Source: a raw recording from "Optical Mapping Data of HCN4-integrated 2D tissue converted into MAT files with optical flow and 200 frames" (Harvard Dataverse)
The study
The deposit holds 25 high-speed optical mapping recordings of cultured 2D cardiac tissue described as HCN4-integrated (HCN4 is a pacemaker channel), processed in Matlab with optical-flow variables, which are not shown here. The project README lists neonatal rat ventricular cardiomyocytes, calcium imaging and a 3 x 3 pixel spatial filter; cell type and calcium imaging are inferred to apply here.

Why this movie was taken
It is one recording of the series, not chosen for its content. Code 0 is undocumented (perhaps dish or camera position), and it is unconfirmed that living, labelled tissue was present. Grey level is normalised signal, inferred brighter for higher calcium; it shows change over time, not anatomy or single cells. Baseline was removed, apparently by a temporal high-pass filter, which can create dark phases and slow recoveries. The 300 frames are each the mean of two stored frames (201-800 of 4,000), 164 x 164 px enlarged 2x, with fixed contrast from -0.4 to 1.0. Grain and flicker can come from the instrument. Frame rate, pixel size, indicator, HCN4-cell location, pacing and drugs are unknown.

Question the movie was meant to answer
Does the normalised signal change over the field during this excerpt and, if so, when, where and in what spatial pattern?

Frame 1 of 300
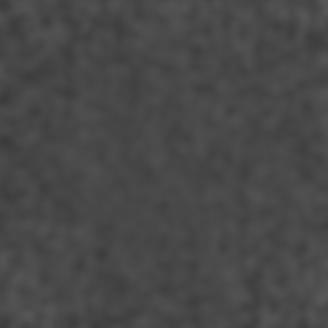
The system is probably a cultured sheet of neonatal rat ventricular cardiomyocytes, with the pacemaker channel HCN4 introduced into some part of it; neither cell type nor living tissue is confirmed for this recording. In such monolayers, an action potential opens L-type calcium channels, and the calcium that enters triggers release from the sarcoplasmic reticulum through ryanodine receptors. SERCA and the sodium-calcium exchanger then clear the cytosol. Gap junctions pass depolarising current to neighbouring cells, so a beat normally crosses the sheet as a wave of calcium rise followed by a slower fall. HCN4 carries an inward current at negative voltages that can drive resting cells toward threshold, so HCN4-expressing cells could act as a pacing site. The recording tests whether calcium changes across the sheet, where a change starts and how it spreads.

At this moment no part of the tissue shows an organised calcium transient. The normalised signal sits close to zero everywhere, with only faint mottling and no front or active focus, as expected of a sheet in diastole between beats. A quiescent or unlabelled sheet would look the same, and the mottling, which may be camera noise, cannot be read as individual cells or calcium sparks.

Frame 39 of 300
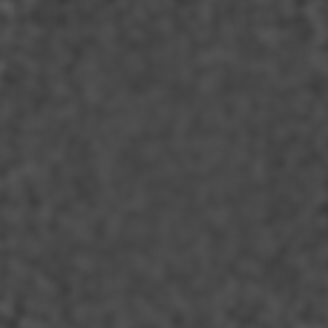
The sheet produces no detectable calcium transient between frames 1 and 39: no region brightens and holds, and no front crosses the field. What does change is the whole field at once, which flickers up and down every three or four frames by less than 0.02 normalised units, for example from its low at 17 to its high at 19. The faint mottling on top rearranges without travelling in any direction. A propagating wave would shift in an ordered way from neighbour to neighbour, and calcium clearance should take longer than the upstroke, so this rapid, leaderless wavering is probably instrument flicker.

If the tissue is alive and labelled, its cells are probably still in diastole, with sarcoplasmic calcium release off and no pacing site, HCN4-driven or otherwise, having brought the sheet to threshold. HCN4 current could be depolarising cells slowly during this time without showing here, because a calcium signal barely reports voltage changes below the threshold for calcium channel opening. Since the frame rate is unknown, this silence gives no beat interval, and it cannot separate a long pause from a quiescent or unlabelled sheet.

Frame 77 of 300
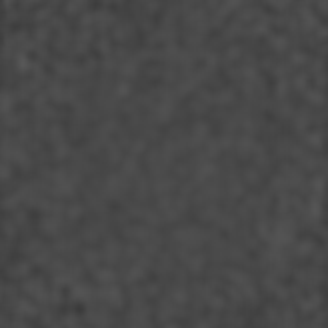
The sheet still shows no calcium transient through frame 77. The whole field lifts together at 66–67, by about 0.016 normalised units, and is back by 68, too small, brief and uniform for a beat spreading between cells. The mottling is stronger toward the margins than in the centre, by nearly twofold, as would be expected if less light reached the detector there and normalisation amplified the noise, so it need not mark more active cells.

The sheet also shows no dark phase of the kind the filter could leave after a large beat. This is only very weak evidence against the tissue still recovering from a recent transient, because the filter seems to flatten changes spread over many tens of frames, including a slow fall in calcium. If living cardiomyocytes are present, they are probably at rest with low cytosolic calcium, and any HCN4 current has not triggered a detectable beat. Very small or brief local calcium releases could still be lost in the noise, and an unlabelled or inexcitable sheet remains equally possible.

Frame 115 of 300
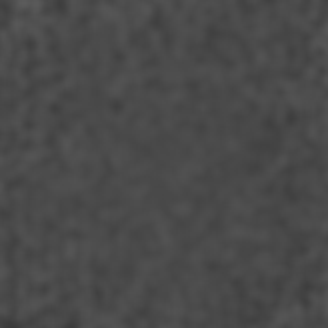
The sheet again fires no detectable calcium transient between frames 77 and 115. The signal stays near zero across the field in every frame, and the brief, faint bright and dark specks neither last nor recruit their neighbours, so none behaves like a pacing focus or the start of a wave.

If living, coupled cardiomyocytes are present, they are probably still at rest. One possible reason is electrical load: resting neighbours can draw current through gap junctions from a small group of pacemaker cells and hold it below threshold. In neonatal rat cultures, induced pacemaker (TBX18) spheroids in broad contact with a ventricular monolayer started only about 17% of beats, but most of them when that contact was limited (PMC6864514). HCN4 current could therefore be flowing without producing a beat, but nothing here shows that it is. An unlabelled or inexcitable sheet would give the same record.

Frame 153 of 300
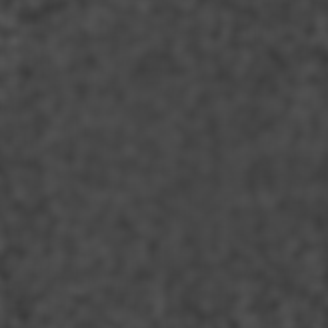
The sheet stays without a detectable calcium transient through frame 153, about halfway through the excerpt. Its signal remains near zero, and even where it changes most, the faint patches and streaks come and go without growing, lasting or passing to neighbouring tissue.

This continued silence argues against sustained re-entry within the field. In other neonatal rat cardiomyocyte monolayers, a rotating calcium wave re-excited the tissue about every 255 ms (PMC4452796), so some part of its path is active at almost any moment, and no frame so far shows an active region. It also argues against rapid, repetitive firing from a pacing site. The field-wide flicker does recur every few frames, but it rises and falls everywhere together, with no focus and no order of spread. If the cells are alive and labelled, SERCA and the sodium-calcium exchanger are probably holding cytosolic calcium low while the sheet waits for a trigger. Whether HCN4 current is flowing remains unknown, and an unlabelled or inexcitable sheet still fits equally well.

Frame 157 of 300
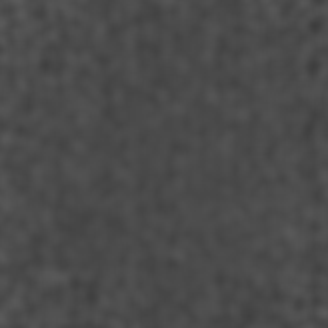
The sheet still shows no definite calcium transient between frames 153 and 157. At frame 157 the signal is marginally higher over much of the field, including toward one margin where a faint patch stands out, but the rise is no larger than the flicker between neighbouring frames, and no edge separates active from resting tissue. Because the signal stays near zero in every frame of this short interval, a brief, large beat did not slip by unseen here.

A faint, diffuse rise could be the foot of a transient, when the first L-type channel openings have begun to trigger sarcoplasmic release but most calcium has yet to enter the cytosol. It could equally be a small drift in illumination or in the filtered baseline. If it is real calcium release, the signal should keep climbing and recruit neighbouring tissue in order; if it is noise, it should fall back. Nothing yet identifies a pacing site or a role for HCN4.

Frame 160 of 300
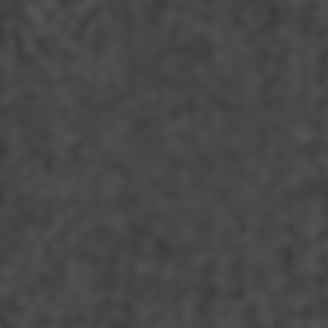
The sheet did not follow the faint rise at frame 157 with a calcium transient. By frame 160 the signal has slipped back to, or slightly below, its earlier level across the whole field, and the faint patch near the margin has gone without growing or recruiting neighbouring tissue. This fails the test set in the last note, so that rise was probably not the foot of a beat. Once triggered, sarcoplasmic release normally reinforces itself and climbs steeply, rather than fading together everywhere at such low amplitude.

The small, field-wide dip is also unlikely to be SERCA and the sodium-calcium exchanger clearing calcium, because no transient came before it. A slight change in illumination or in the filtered baseline explains a uniform shift more simply. If living, labelled cardiomyocytes are present, they are probably still in diastole, and nothing yet shows whether HCN4 is bringing any of them toward threshold.

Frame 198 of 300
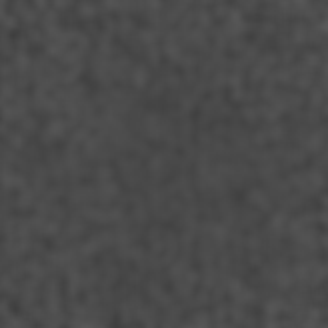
The sheet fires no detectable calcium transient between frames 160 and 198. Its signal stays near zero, and the faint mottling reshuffles without a lasting focus or an advancing front. The whole field keeps flickering, with dips at 173, 190 and 196 and lifts at 182 and 192, all within 0.02 normalised units of zero. The swing from 190 to 192 takes only two frames.

Shifts this frequent and this quickly reversed support an instrumental cause, and they are too rapid for slow baseline drift. Cells releasing calcium as a wave passed would probably rise in sequence and much more strongly, and would clear it more slowly than they released it, though nearly simultaneous activation could look uniform if conduction were fast relative to the sampling.

If living, labelled cardiomyocytes are present, they are probably still in diastole, with calcium uptake and extrusion balancing any small leak from the sarcoplasmic reticulum. Whether HCN4 is depolarising any of them remains unknown, and a quiescent or unlabelled sheet fits equally well.

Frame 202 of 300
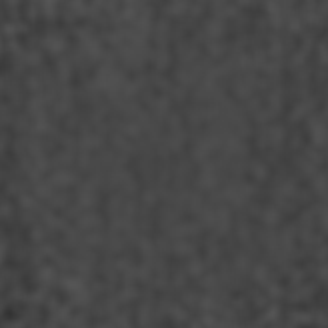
The sheet fires no calcium transient between frames 198 and 202. Its signal stays near zero in every frame of this unbroken run, so no brief, strong beat was missed here. At frame 202 tissue along two opposite margins reads marginally lower than the centre, but the dip appears only in this last frame, has no sharp edge and is barely larger than the earlier flicker.

A real fall in cytosolic calcium is an unlikely cause, because resting cells already hold it low and no transient came before that SERCA and the sodium-calcium exchanger could be clearing. A small illumination shift, amplified by normalisation if the margins are dimly lit, is simpler. The baseline filter could also pull the signal down just before a large beat if it was run in both directions, which is not known. In that case the dip should deepen and a steep rise follow; noise should simply revert. Nothing yet points to HCN4-driven pacing.

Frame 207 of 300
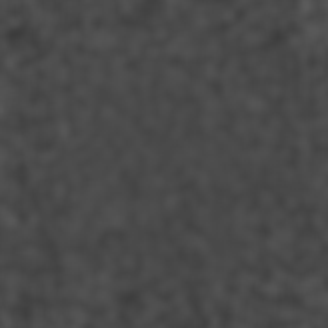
The sheet fires no calcium transient between frames 202 and 207, and the dip along its margins does not become the prelude to a beat. The dip deepens at frame 203 and spreads to the centre, but at 204 the signal only returns to about zero; it then wavers within the usual flicker and ends slightly higher at 207. The deepening met the first half of the last note's test, but no steep rise above baseline followed, so the dip was most likely flicker rather than a filter effect ahead of a large transient.

The faint dark patches near one margin change shape and place from frame to frame without recruiting neighbouring tissue, unlike a wave passed through gap junctions. If living, labelled cardiomyocytes are present, their L-type channels and ryanodine receptors are probably still mostly closed. The lift at 207 is no larger than the one at 157 that faded, so it gives no sign of an HCN4-driven beat.

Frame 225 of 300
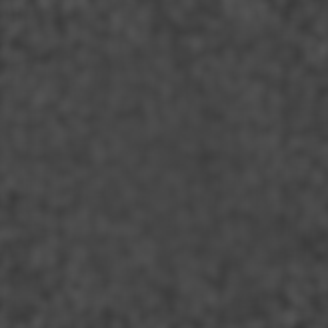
The sheet fires no detectable calcium transient between frames 207 and 225. The slight lift at 207 is gone by 210, and the whole field then wavers within its usual flicker, ending marginally lower at 225. Where the signal changes most, near one margin, a small dark spot at 216 has no counterpart at 219 and recruits no neighbouring tissue, so it marks neither a focus nor a wave.

If living, labelled cardiomyocytes are present, their sarcoplasmic stores are probably retaining calcium without large-scale release. In other cardiomyocytes, overloaded stores can release calcium spontaneously as slow waves inside single cells; nothing here suggests this, but unsynchronised waves could average out or be lost in noise at this resolution. HCN4 current could still be flowing below threshold, and a quiescent or unlabelled sheet fits equally well.

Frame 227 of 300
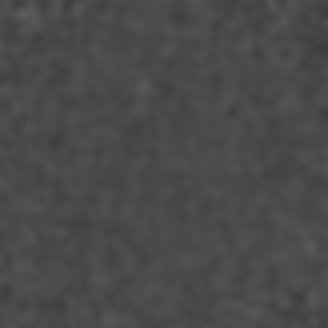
The sheet fires no detectable calcium transient between frames 225 and 227. Its signal stays near zero in all three consecutive frames, so no strong beat slipped between them. The whole field ends marginally higher at 227, undoing the slight dip at 225, and the faint light and dark patches are replaced from one frame to the next without a shared focus, growth or an ordered shift to neighbouring tissue.

This lift is no larger than those at 157 and 207, which both faded, so a small change in illumination or baseline is its simplest cause. If it were the foot of a beat, sarcoplasmic release should make it climb steeply from here. Living, labelled cardiomyocytes, if present, are probably still in diastole, and the record says nothing about whether HCN4 current is flowing below threshold.

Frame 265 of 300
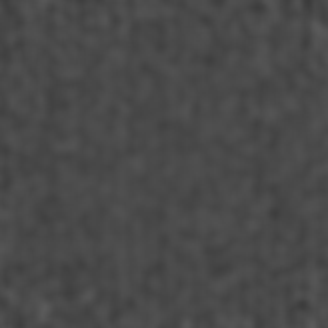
The sheet fires no detectable calcium transient between frames 227 and 265. The slight lift at 227 wavers on to 229 and is gone by 231, so it was probably not the start of a beat, and every later frame stays within the usual flicker. Even where the signal changes most, toward one margin, faint patches are replaced without growing or recruiting neighbouring tissue. Fine parallel streaks at 265, like those at 234 and 253, run along the detector's own axis and are more likely readout noise than aligned cells.

A real beat should leave a longer trace. In paced neonatal rat monolayers at room temperature, calcium took about 65 ms to rise and about 280 ms from activation to fall by just 30% (PMC5943481), so a fast camera would probably record a sharp upstroke and a slower decline, although the frame rate is unknown. Living, labelled cells, if present, are probably still at rest, without effective pacing from HCN4 or any other source; an unlabelled or inexcitable sheet remains equally possible.

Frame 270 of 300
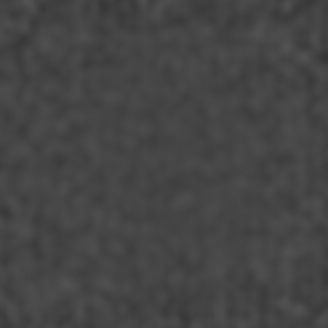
The sheet fires no detectable calcium transient between frames 265 and 270. Its signal stays near zero in all six consecutive frames, so no strong beat lasting a frame or more was missed here. The fine parallel streaks at 265 fade to the usual background by 267, which supports reading them as detector noise, since aligned cells would stay in place.

The whole field lifts slightly to 268, then falls within two frames to 270, its lowest point so far, though still only 0.02 normalised units below zero. SERCA and the sodium-calcium exchanger are unlikely to be the cause: the preceding lift is no larger than the ordinary flicker, and cells would have to lower their calcium together across the field, faster than they had raised it. Instrument flicker, as in the earlier shifts, fits better. Living, labelled cells, if present, are probably still at rest; subthreshold HCN4 current would not show, and an unlabelled or inexcitable sheet remains possible.

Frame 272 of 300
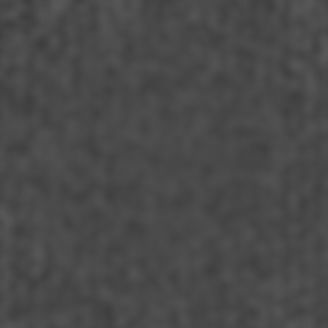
The sheet fires no detectable calcium transient between frames 270 and 272. Its signal stays near zero in all three consecutive frames, and the dip at 270 has reversed by 272, when the whole field reads only just above zero. Tissue near one margin changes most, but its faint patches are replaced from frame to frame, with no focus that grows and no edge between active and resting cells.

The quick, field-wide reversal supports reading the dip as instrument flicker. The signal at 272 stands no higher than it did at 157, 207 or 227, none of which led to a beat, so this is mostly a return to baseline rather than a new rise. If ryanodine receptors were starting to open in numbers, the signal should climb steeply over the coming frames. Living, labelled cells, if present, are probably still in diastole, and subthreshold HCN4 current, if any, remains invisible here.

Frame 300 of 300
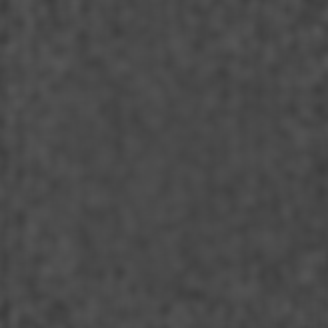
The sheet ends the excerpt without a detectable calcium transient. The signal does not build after 272: it flickers through small lifts such as 277, dips over the whole field at 295–296 and is back by 297, all within the earlier range. Even where the signal changes most, near one margin, faint patches are replaced without growing or recruiting neighbouring tissue.

For the question asked, the whole field wavers together by at most 0.02 normalised units either side of zero, with no origin, front or direction in any frame; a travelling rise of about 0.05 units would have stood out. Three other recordings of the series show the same flicker and grain, so an instrumental source is likely and no beating sheet is available for comparison. Living, labelled cardiomyocytes, if present, probably stayed in diastole, with L-type channels and ryanodine receptors mostly closed and no HCN4-driven site capturing the sheet. This does not show that HCN4 fails to pace: the excerpt covers 600 of 4,000 stored frames at an unknown rate, so a slow rhythm could fall outside it. Subthreshold HCN4 current would be invisible, and an unlabelled, inexcitable or absent sheet fits equally well.

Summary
In a cultured cardiomyocyte sheet, an action potential opens L-type channels, ryanodine receptors release stored calcium, and SERCA and the sodium-calcium exchanger clear it. Gap junctions normally pass the beat on as a wave, and cells expressing HCN4 could start it by depolarising toward threshold.

Here the sheet, if living and labelled, fired no detectable calcium transient from frame 1 to frame 300. Faint mottling reshuffled without a lasting focus or a front, while the whole field flickered together throughout, peaking every three or four frames and never moving more than 0.02 normalised units from zero. The lifts at 66–67, 157, 207–208 and 268, and the dips at 108, 190, 203 and 270, are only some of its larger swings; each reversed within a few frames. This rapid, leaderless flicker fits the instrument better than calcium release and removal. Any cells present were probably in diastole, but a quiescent, inexcitable, unlabelled or absent sheet would look the same.

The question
The normalised signal changes only weakly, and everywhere at once, with no origin, front or direction in any of the 300 frames. A travelling rise of about 0.05 units would have stood out. Slow changes spread over many tens of frames would not, because the filter appears to flatten them. The flicker has a weak regular part repeating every 2.5 frames, in step across the field. The movie does not say why the sheet is silent. Nor does it test HCN4 pacing, because subthreshold depolarisation is largely invisible to calcium imaging and the excerpt covers 600 of 4,000 stored frames at an unknown rate.

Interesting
First, no re-entrant wave or rapid focus appeared. If the tissue is alive, it may be stably resting, with any HCN4 current too weak against the load of coupled neighbours; broad contact with a ventricular sheet likewise limits capture by induced pacemaker spheroids (PMC6864514). Confidence is high for the absence of detectable wave activity, low for the cause. Viewing all 4,000 frames, pacing the sheet, and adding isoproterenol or the HCN blocker ivabradine would help; voltage dye could reveal subthreshold depolarisation.

Second, the field-wide flicker is probably instrumental. Three other recordings of the series show flicker of similar size and the same 2.5-frame component, and none shows a beat. The flicker also grows nearly twofold from centre to corners. If the signal is divided by resting brightness, that suits a readout fluctuation better than a change in lamp output, which should shift all parts by a similar fraction. A cell-free dish, raw traces and lamp monitoring would separate them; a true calcium signal should disappear with ryanodine and nifedipine.

Third, mottling is about twice as strong at the corners as in the centre. Sparse or poorly loaded cells could weaken fluorescence there, but the other recordings share almost the same pattern, so dim light at the edge of the optics is likelier. Raw brightness, a uniform fluorescent slide and staining for nuclei and connexin 43 would distinguish these; my confidence in a biological cause is low.

